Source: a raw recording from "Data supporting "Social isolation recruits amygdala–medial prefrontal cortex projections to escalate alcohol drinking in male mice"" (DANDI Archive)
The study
The authors image neurons in the basolateral amygdala or medial prefrontal cortex of male mice, before or during social isolation, in drinking and social tasks. They ask how isolation and the amygdala-prefrontal pathway affect alcohol drinking and neural responses to alcohol and social contact.

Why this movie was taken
It is one trial (11 of 30) of a cued two-bottle session, 10% sucrose versus water, in freely moving mouse Cohort13b-M2-1 during isolation. It is one recording of many and was not chosen for what it shows. Prelimbic cortex was imaged by one-photon miniscope through a GRIN lens; GCaMP7f brightens when a neuron is active. Left: background-filtered fluorescence. Right: each pixel minus its 25th percentile in this clip (a difference, not dF/F), so steady brightness is removed. 200 frames, 3 raw frames averaged in each, about 0.3 s apart, 0 to 59.7 s. Cue light at 9.8 s signals about a minute of access to both bottles. Amygdala axon terminals were optogenetically stimulated on this trial; on and off times are not stored. Sucrose licks were logged at 14.9-39.7, 43.1-44.7 and 54.8-59.7 s; no water licks. The animal is not visible. No motion or bleaching correction was made for this clip; scale not recorded; view may be rotated or mirrored.

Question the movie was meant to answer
Does prefrontal activity change around the cue, the licking bouts or the stimulation trial, and if so in which parts of the field and when?

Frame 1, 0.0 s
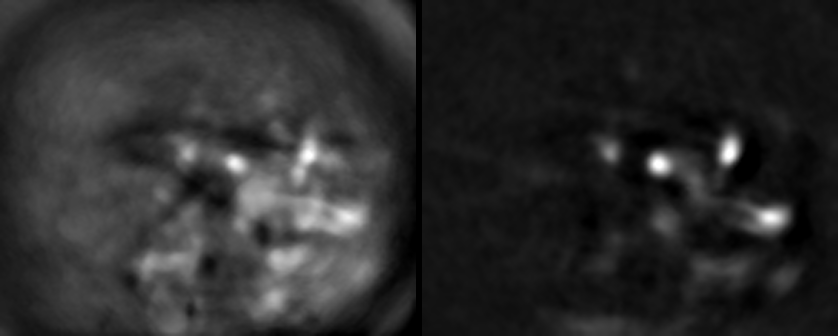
Prelimbic cortex is already active about 10 s before the cue, but in only a few places. In the difference view, three compact sources stand well above their own low level for this clip, with a fainter fourth beside them. The roundest is probably a single soma. The one nearest the lens edge trails into dimmer streaks that could be its dendrites or overlapping neighbours, since one-photon imaging blurs depth. Weaker patches suggest modest or out-of-focus activity. The opposite half of the field is nearly flat, so its cells are silent, steady, poorly labelled or out of focus. Dark gaps in the fluorescence view are probably blood vessels.

When a neuron here fires, calcium enters through voltage-gated channels and GCaMP7f brightens, then fades over roughly a second or less as calcium is cleared, so sustained brightness implies repeated spiking. From other work, prelimbic neurons combine cue, reward and social information. Basolateral amygdala axons release glutamate onto pyramidal cells and interneurons, so stimulating them can excite some neurons and suppress others through local inhibition.

The trial asks whether this ensemble changes with the cue, sucrose licking or amygdala input. This activity precedes cue and licking; whether stimulation is on is unknown.

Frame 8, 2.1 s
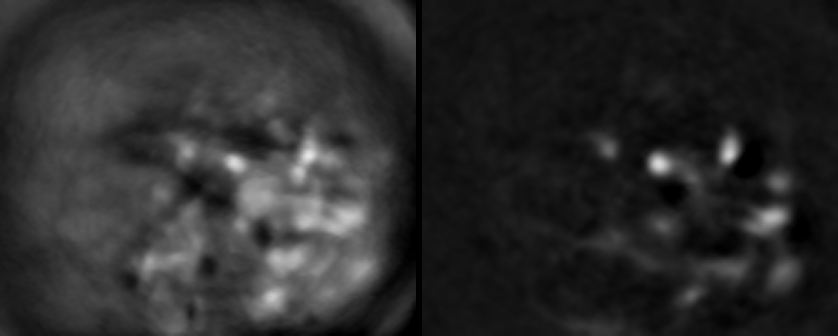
Prelimbic activity is shifting from the initially bright cells to others in the same half of the field, still more than 7 s before the cue. The round soma and its oval neighbour dim only gradually over 2 s, slower than GCaMP7f would fade if spiking simply stopped, so they are probably still firing at a declining rate. The lens-edge source falls more and loses most of its streaks. If these were its dendrites, calcium may be clearing faster there than in the soma; overlapping cells falling quiet would look the same.

Meanwhile, a small source emerges from about 1.2 s, the patch near the lens edge strengthens, and another compact source appears beside it by 1.8-2.1 s. These staggered onsets suggest separate cells being recruited rather than one synchronous volley. Dark hollows deepen beside the bright cells, perhaps from neighbours quieting, but background filtering or slight motion could also produce them. The opposite half stays flat. Such turnover is probably ongoing activity; a stimulation effect cannot be excluded.

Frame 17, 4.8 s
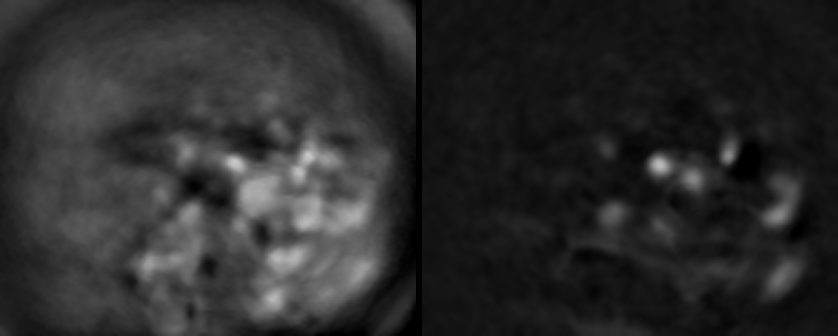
Prelimbic activity keeps passing between individual cells, still 5 s before the cue. A compact source comes on between 3.0 and 3.6 s in tissue that was nearly flat, then weakens slightly by 4.8 s. This fits a short burst of spikes followed by calcium clearance. Another cell, at the end of the faint tail beside the round soma, climbs gradually and is distinct by 4.8 s, so that tail was probably at least partly a neighbour rather than only a dendrite. The round soma and the oval source keep fading slowly, while the two lens-edge sources merge into an arc, probably overlapping cells active together.

The hollow beneath the round soma fills over about 0.6 s, but the one beside the oval source persists. That bright-dark pair could mean a quieter neighbour or slight tissue displacement. A thin curved line through the flatter tissue is clearest near 3.3 s. It is much stronger than the small sideways tissue shift could produce, so it is probably an active dendrite, although no soma can be assigned to it and a focus change cannot be excluded. The staggered onsets offer no sign of a field-wide stimulation response.

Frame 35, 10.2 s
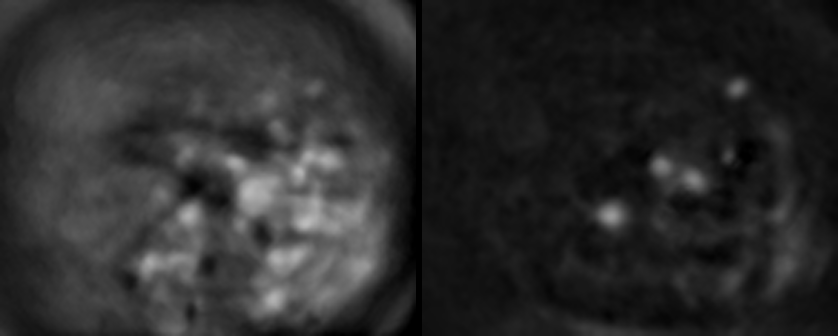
Around the cue, a few prelimbic cells become more active while the earlier pattern winds down. Until 9.3 s most sources weaken: the round soma and oval source keep fading, consistent with declining firing. Then a cell switches on in previously flat tissue beyond the main cluster. It is already at half its peak by 9.6 s, so its burst probably began just before the cue at 9.8 s and was not triggered by the light. The compact cell recruited earlier brightens sharply from 9.9 s, and the round soma's neighbour strengthens by 10.2 s. For these two a cue response is possible, but so are spontaneous firing and stimulation. The opposite half shows no comparable response.

The hollow beside the oval source persists as that source fades, then partly fills by 10.2 s. This favours a separate neighbour that was quiet and is regaining calcium, over displacement alone. Conversely, the lens-edge arc stretches into a long curved band before fading; I earlier favoured cells active together, but tissue movement may contribute. The streak beside the compact cell at 6.6-7.5 s could be a dendrite or similar movement.

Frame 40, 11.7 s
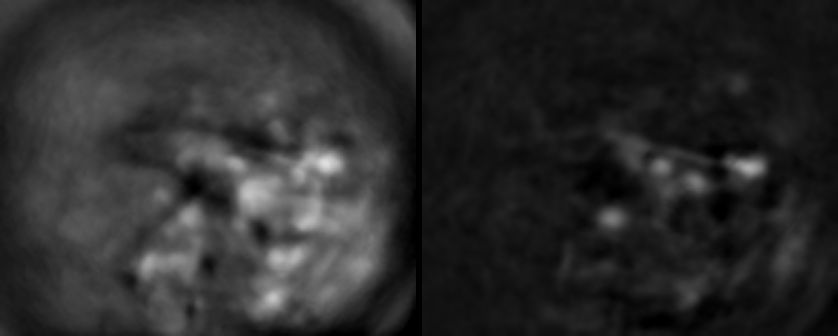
Within two seconds of the cue, prelimbic activity moves to another cell group. The tissue beside the old oval source, dark until just before the cue, brightens from 10.2 s and climbs steadily to become the brightest source by 11.7 s. It also brightens in the fluorescence view, fitting a neuron firing repeatedly as calcium accumulates, and strengthening the case for a separate cell. The two cells that brightened around the cue decline: the outlying one halves by about 11.1 s, a brief burst followed by clearance, while the compact one fades more slowly. The onset suits a cue response or anticipation, since licking starts only at 14.9 s, but spontaneous firing and stimulation remain possible.

A thin branched line spreads from this neuron into the otherwise flat half. It brightens together with the soma from 10.2 s, peaks near 11.1 s and is dimming by 11.7 s while the soma still climbs. This is probably the neuron's apical dendrite, lit by back-propagating spikes and clearing calcium faster. It lies along a dark vessel, but the sideways tissue shift is too small to light a vessel edge this strongly, and so fast an onset does not suit a change of vessel diameter.

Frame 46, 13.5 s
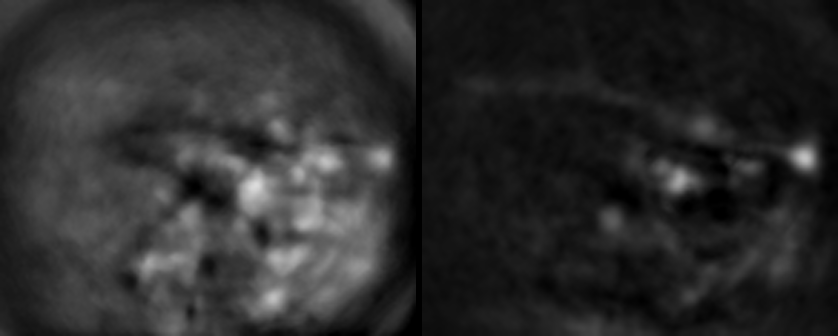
Activity passes to another set of prelimbic cells about 3 s after the cue, before the first logged lick. The cell that led at 11.7 s fades steadily, fitting reduced firing and calcium clearance. From 12.9 s a cell near the lens edge switches on and is the brightest source by 13.5 s, also appearing in the fluorescence view. This fast rise fits a spike burst. The tissue beside the earlier compact cell brightens over the same 0.6 s, and a weaker source appears across the vessel. Such near-joint onset, within about 0.3 s, could reflect shared input, perhaps approach or lick preparation, or amygdala stimulation, but chance remains possible.

A faint, forked line grows with these cells, reaching far into the flat half, and a short stretch leads from the lens-edge soma toward it, passing the source across the vessel. It is probably an active dendrite of one of these two neurons; sideways tissue shift is far too small to create it. Prelimbic apical dendrites run toward the midline, so the flat half may be dendrite-rich, cell-poor superficial cortex; that is a guess.

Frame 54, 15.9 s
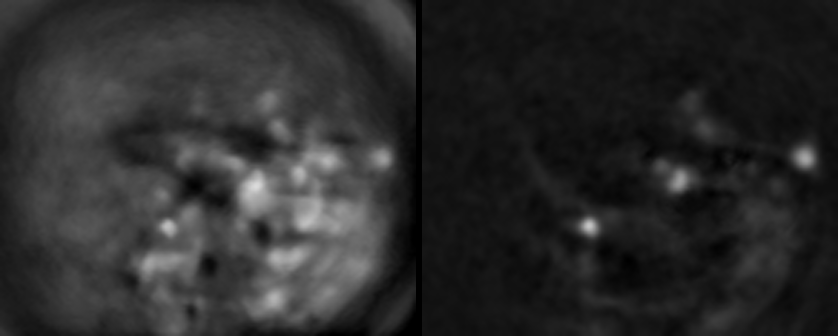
As sucrose licking begins, a prelimbic cell that had been quiet in this clip fires strongly. It is at most faint at 15.0 s but visible by 15.3 s and bright by 15.6 s, in both views, and stays bright at 15.9 s. This onset falls within about 0.4 s of the first logged lick (14.9 s), so it could reflect licking or taste, but one event cannot exclude coincidence or stimulation. A thin curved line appears with it, running from the soma toward the flat half, then weakens by 15.9 s while the soma stays bright. This is probably its dendrite, whose small volume can clear calcium faster, and it supports the idea that the flat half contains dendrites.

A weaker cell beyond the vessel fires briefly, peaking at 15.3 s. The lens-edge cell peaks near 14.1 s and then declines, while the compact pair loses only about a third of its rise, so some pre-lick activity continues into drinking. The earlier forked line has lost more than half its signal by 15.0 s, ahead of the lens-edge soma, compatible with faster dendritic clearance if they belong together. No field-wide response appears at lick onset.

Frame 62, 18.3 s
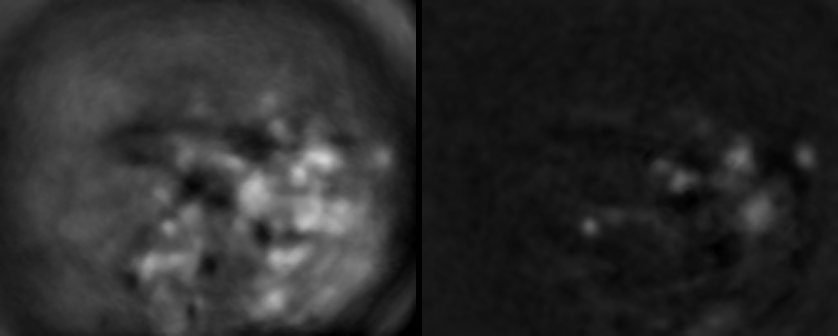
About 1.5 to 3 s into sucrose drinking, prelimbic activity shifts from the cells active before and at lick onset to two regions in the densely bright cluster. The lick-onset cell has lost about a quarter of its signal by 16.8 s and about half by 18.0 s, although licking continues. Its burst was therefore transient: if lick-related, it marks the start of drinking rather than each lick. Its curved process is gone by 16.8 s, again before the soma. A faint line toward the cluster then persists as the soma dims, so it may be another neurite or tissue displacement.

The lens-edge cell and compact pair decline gradually, and the source beyond the vessel nearly vanishes. Meanwhile one broad source builds slowly and levels off by about 18.0 s; a second emerges from 17.1 s and is distinct by 18.0 s. These slow ramps suggest increasing repeated firing, and their width suggests deeper or overlapping cells, though movement of already bright tissue could contribute. Taste, drinking or stimulation could drive them; the staggered onsets argue against one synchronous volley.

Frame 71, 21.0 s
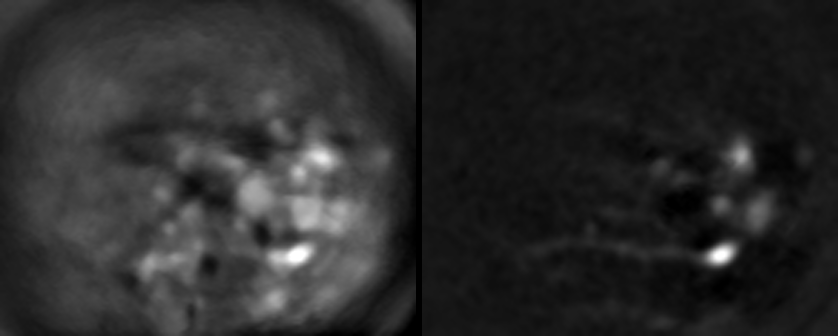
About 5 s into sucrose drinking, one prelimbic neuron fires strongly and becomes the brightest source. Its site is a dark hollow at 19.2 s, but the soma is visible by 19.8 s and climbs through 21.0 s in both views, fitting repeated spiking while calcium accumulates. The hollow suggests this cell was at its quietest just before firing, though background filtering could contribute.

By 20.1 s a long process links the soma to the flat half and stays lit while the soma brightens, probably an apical dendrite carrying back-propagating spikes. This is the clearest evidence yet that the flat half contains dendrites; displacement would not explain such a matched onset.

A small cell in the cluster also switches on by 19.2 s, then partly fades, while one compact source above it strengthens. The lens-edge cell and lick-onset soma nearly vanish. Licking continues throughout, so ongoing drinking alone does not explain this turnover; stimulation remains possible, but no field-wide volley appears.

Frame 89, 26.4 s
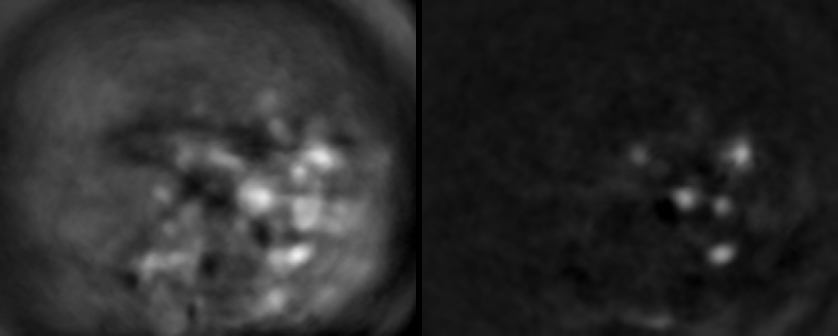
About 6 to 11.5 s into drinking, prelimbic activity becomes a slow wind-down of earlier cells, with single neurons joining one at a time. The strongly firing neuron fades over 5 s, too slowly for clearance alone, so it probably keeps spiking at a falling rate. Its long process dims first and is essentially gone by 24.6 s, again fitting faster dendritic clearance. The broad source also nearly vanishes, while the upper compact source stays nearly steady.

The small compact cell strengthens by 22.8 s, a neuron beside the vessel switches on by 23.7 s, and both then decline, as expected of short bursts. By 26.4 s another source appears within the former hollow, and the round body there brightens in fluorescence. That hollow was therefore probably a brightly labelled neuron below its usual calcium level, now firing again; the remaining dark edge may reflect slight displacement or background filtering.

Licking continues throughout, so these staggered onsets are not explained by drinking state alone, and no synchronous stimulation response is evident.

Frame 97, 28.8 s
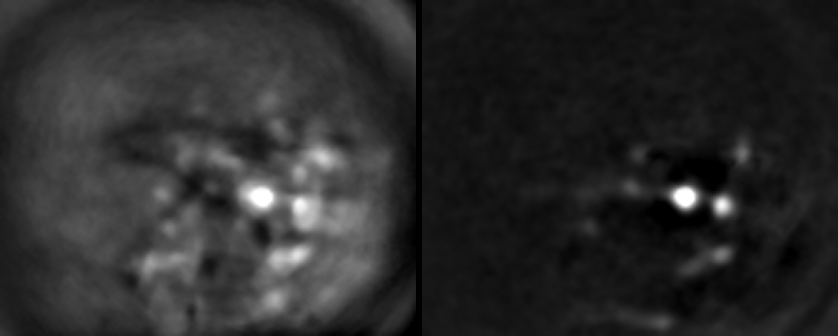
About 12 to 14 s into drinking, the neuron that had just restarted in the former hollow becomes the strongest source. Its soma climbs from 26.7 s, steeply by 27.3 s, and keeps gaining through 28.8 s in both views, fitting sustained spiking with calcium building up. A faint line toward the flat half, with a weak spot along it, accompanies the rise and is probably its dendrite, though the spot could be another cell.

Its neighbour toward the lens edge stays dim until 27.9 s, then brightens sharply by 28.5 s. This lag of about a second suggests separate recruitment, possibly through local excitation or shared input, rather than one volley. The upper compact source fades, while the lower oval source dims slightly as a tail appears from 27.9 s: an overlapping neighbour or a neurite.

Dark tissue deepens around the two brightening cells. Background filtering can create such a surround, so this is weak evidence for inhibition, and earlier hollows deserve the same caution.

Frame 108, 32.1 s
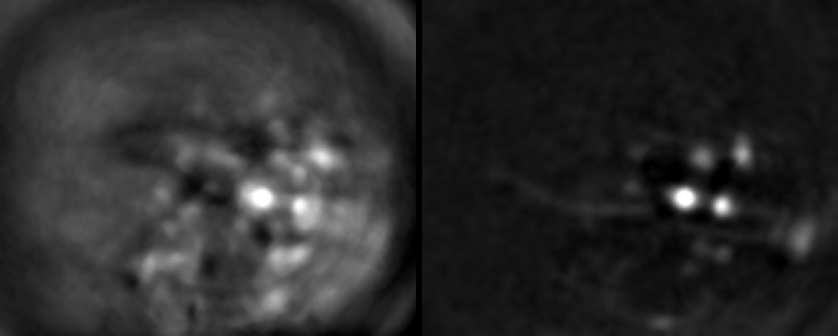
About 14 to 17 s into sucrose drinking, the two leading prelimbic neurons keep firing while others join near the lens edge and within the cluster. Both somata stay bright for over 3 s, far longer than calcium clearance after one burst, so they are probably still spiking; the stronger saturates the display, hiding small changes. A source toward the lens edge appears by 30.6 s and weakens by 30.9 s, and a broader one farther out builds through 32.1 s.

From 30.9 s a long, thin process emerges in the flat half, passing just beneath the bright pair, with faint streaks continuing toward that outer source. Because the pair does not brighten with it, this is more likely an apical dendrite of the newly active lens-edge neuron, although displacement could contribute.

Another neuron emerges by 31.5 s within the dark surround above the pair, while the lower oval source and its tail fade. These separate onsets again suggest gradual recruitment; no synchronous stimulation response appears.

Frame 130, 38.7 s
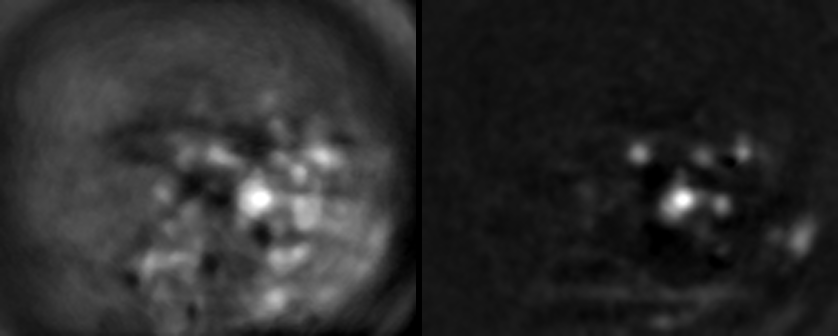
The leading prelimbic neuron keeps firing about 17 to 24 s into drinking, but less strongly: judged from its unsaturated flank, it loses roughly 40% of its rise between 31.5 and 36 s while licking continues, then holds. Its companion drops by 34.2 s and stays lower, apart from a brief partial rebound at 37.5 s. A lobe on the leader's side grows from 34.2 s, perhaps an overlapping neighbour or proximal dendrite. A small spur appears abruptly at 37.2-37.5 s at the site of a neuron that fired at 12.9-13.5 s, so it is probably that neuron firing again.

The lens-edge neuron strengthens to about 33.9 s, then declines. At 34.2 s a thin process runs from it beneath the pair, strengthening the case that the earlier process was its dendrite; that line is gone by 35.4 s while the soma stays lit, again fitting faster dendritic clearance.

A diffuse source toward the flat half appears by 34.2 s and fades slowly, perhaps a deeper cell. A compact neuron beside the vessel switches on by 36.6 s in both views. Broad parallel bands with no obvious soma emerge by 37.5 s, stronger than sideways tissue shift alone would make, so perhaps out-of-focus dendrites. Recruitment remains staggered, with no synchronous stimulation response.

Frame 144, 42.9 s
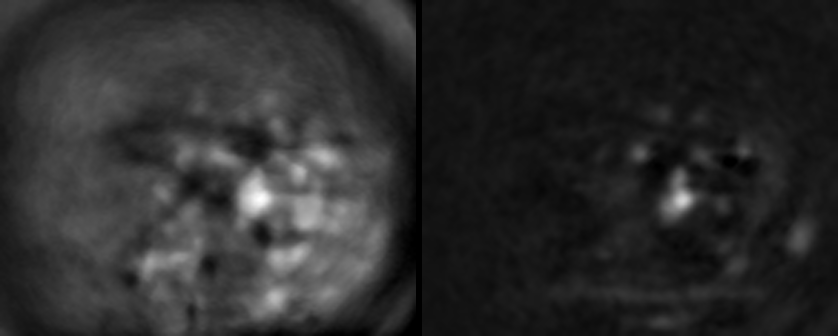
Prelimbic activity winds down over the pause in drinking (39.7-43.1 s), mostly without new cells replacing those that fade. The leading neuron, already well below its peak before the pause, holds until about 39.6 s and then loses roughly another third by 42.9 s; its companion, the vessel-side neuron and the upper cluster cells also weaken. This decline over seconds is slower than clearance after spiking stops, so firing probably tapers. Its timing fits reduced drinking-related drive, but the leader's decline began during licking, and one pause cannot exclude the end of stimulation or spontaneous decline.

The leader's spur steps up again at 39.3 s, just before the last lick of the bout, and outlasts the soma's plateau, becoming a more distinct lobe by 42.9 s. Its separate steps show an overlapping neighbour rather than a proximal dendrite, which should follow its soma and probably clear sooner. The dark tissue beneath the leader lightens as it dims, supporting background filtering over inhibition.

Faint sources emerge across the vessel at 42.3-42.9 s, just before licking resumes, but are too weak to call anticipatory. The parallel bands weaken yet persist; they are too strong to be sideways displacement alone, but a focus change remains possible.

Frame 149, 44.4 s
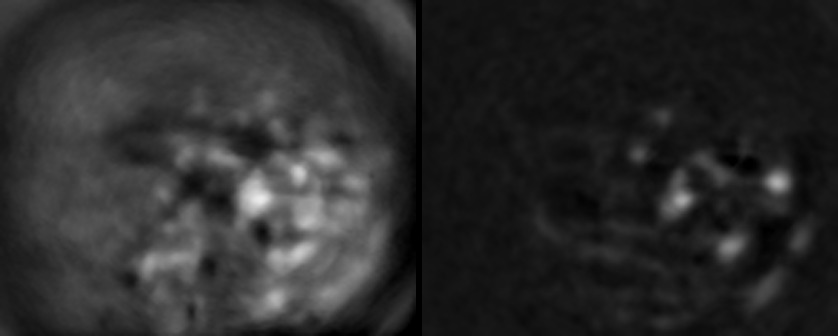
As the mouse resumes sucrose drinking (43.1-44.7 s), new prelimbic neurons on the lens-edge side start firing, ending the wind-down seen during the pause. One compact soma is faint at 43.2 s, clear by 43.5 s and on a plateau by 44.1 s, as expected of a spike burst. A second, in the cluster below, starts at about 42.9 s and climbs more slowly through 44.4 s, and an elongated source near the lens edge builds over the same period, distinct by 43.8 s. Their near-joint start suggests shared input from licking, taste or movement; stimulation or coincidence could also explain it. The old leader keeps dimming, so renewed drinking does not re-excite every recently active cell.

Faint curved lines spread through the flat half from 43.5 s as the parallel bands fade. They strengthen together with the new cells and are too strong for the small sideways tissue shift, so they are probably dendrites of those cells, though a focus change could contribute. A short streak below the dark hollows strengthens by 44.4 s, perhaps a neurite or an overlapping cell.

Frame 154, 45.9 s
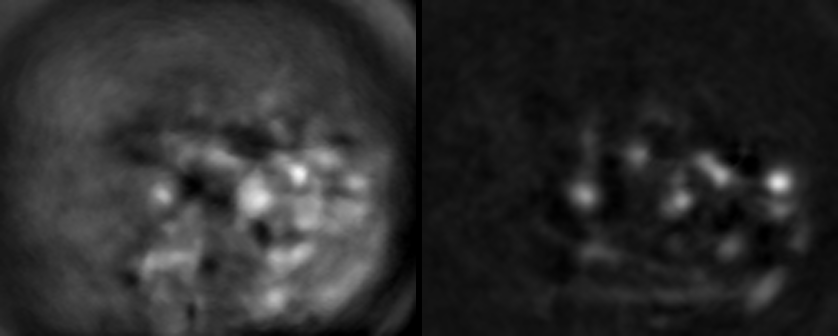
Prelimbic neurons are recruited again just after the short drinking bout ends at 44.7 s, so the earlier pause-related wind-down does not repeat. A soma on the flat-half side of the vessel is inconspicuous until 45.3 s, appears by 45.6 s and is bright in both views by 45.9 s, fitting a spike burst. A thin process appears with it, probably a dendrite, though it runs across the direction of the other lines. The small vessel-side cell and the compact lens-edge soma also brighten at 45.6-45.9 s, suggesting shared input from stopping licking, moving away or stimulation; chance remains possible.

The short streak below the hollows grows steadily into an elongated source with a brighter end, more likely a soma with a proximal dendrite or overlapping cells than a thin neurite. The lower cluster cell fades, consistent with calcium clearance.

One curved line in the flat half comes to reach the elongated lens-edge source, and the two rise together to about 45.3 s and then ease off. This joint course favours a soma and its dendrite. By 45.9 s a straighter line replaces it along the course of the earlier parallel bands, so its owner is less certain.

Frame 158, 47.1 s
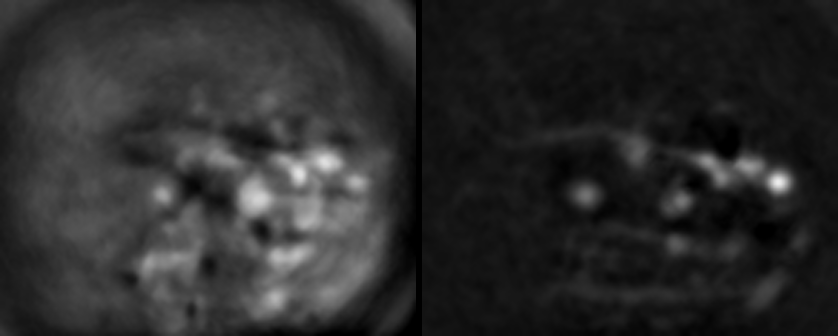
About 1.5 to 2.4 s after the short drinking bout ends, a prelimbic neuron between the elongated source and the compact lens-edge soma starts firing, while the compact soma stays bright. It is quiet at 45.9 s, faint at 46.2-46.5 s and bright in both views by 47.1 s, fitting repeated spiking. Its position is that of the neuron that led at 11.7 s, so it is probably the same cell firing again. Its site borders the dark hollow, now confined to the far side.

From 46.2 s a long process rises with it and extends into the flat half past the vessel-side cell. The vessel-side cell dims as this line strengthens, and the line retraces the forked path that lit when the same neuron fired after the cue. It is therefore very probably this neuron's apical dendrite; a chance tissue shift would not pair twice with the same soma.

The flat-half soma fades after its crossing process disappears, again fitting faster dendritic clearance. The elongated lens-edge source weakens along with the straight line that reached it. Below, a small cluster cell rises gradually as its neighbour fades. Such staggered turnover while the mouse is not licking argues against licking as its only driver; stimulation remains possible.

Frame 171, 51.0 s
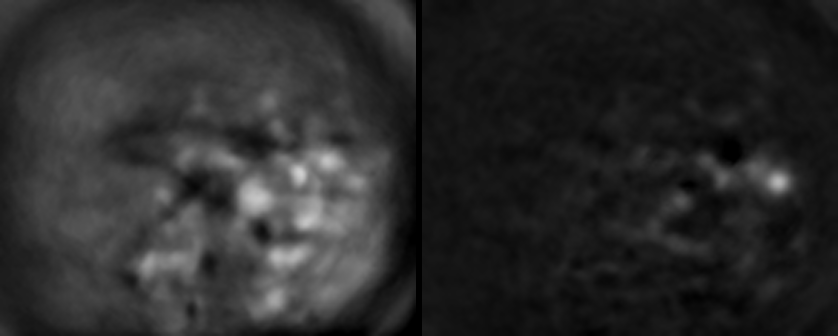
Prelimbic activity winds down about 2.5 to 6 s after the short drinking bout ends, resembling the earlier pause but after a delay. The neuron that fired last peaks near 47.7 s, then fades, while the compact lens-edge soma dims slowly and remains the strongest source, so its firing probably tapers. The flat-half soma has lost about 70% of its signal by 49.2 s, and the elongated lens-edge source dims more slowly. Reduced drinking-related drive could explain this, as could the end of stimulation or spontaneous decline.

The long process peaks with that neuron at 47.7 s and is down to about 40% by 49.2 s, when the soma still keeps about two thirds of its signal, again fitting faster dendritic clearance. It passes the near end of the elongated source below the hollow, which may simply overlap it. A second thin line joins the small lower-cluster cell and fades before that soma, probably as its dendrite.

A small source on the far side of the hollow appears at 49.5-49.8 s and fades, perhaps a brief burst. A faint bent line below the cluster by 51.0 s could be neurites or displacement.

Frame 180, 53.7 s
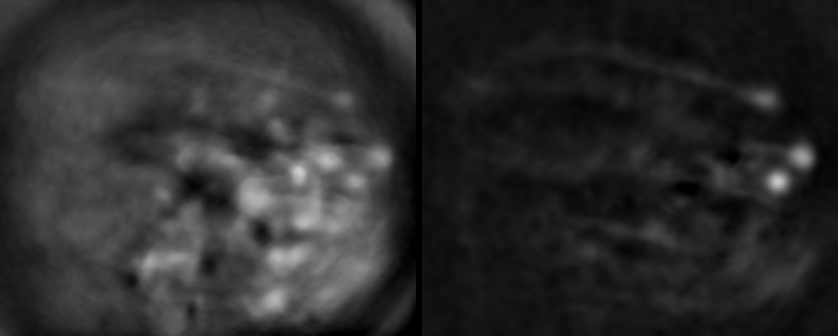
Prelimbic activity rebounds 1 to 2 s before sucrose licking resumes at 54.8 s. The compact lens-edge soma keeps dimming until about 52.2 s, then brightens again by 52.8 s, fitting renewed spiking, while the fainter source beside it fades. Two more neurons follow from 53.4 s, distinct in both views by 53.7 s: one farther out, away from the cluster, and one at the lens edge. The latter lies at the site that switched on at 12.9 s, about 2 s before the first bout, so it is probably the same cell, now leading licking by about 1.4 s.

The outlying soma lights up together with a long, smoothly curving process that crosses most of the flat half. This is probably its apical dendrite carrying back-propagating spikes, and it is among the clearest soma-dendrite pairings so far. A fainter line leads from the lens-edge soma in a similar direction.

A neuron firing before two bouts suggests a signal for approach or lick preparation. The matching site in an unstimulated trial of this mouse also fires about 1 s before drinking, so stimulation is not required. However, this cell stays quiet before the 43.1 s bout, which followed only a short pause, and the sample is small.

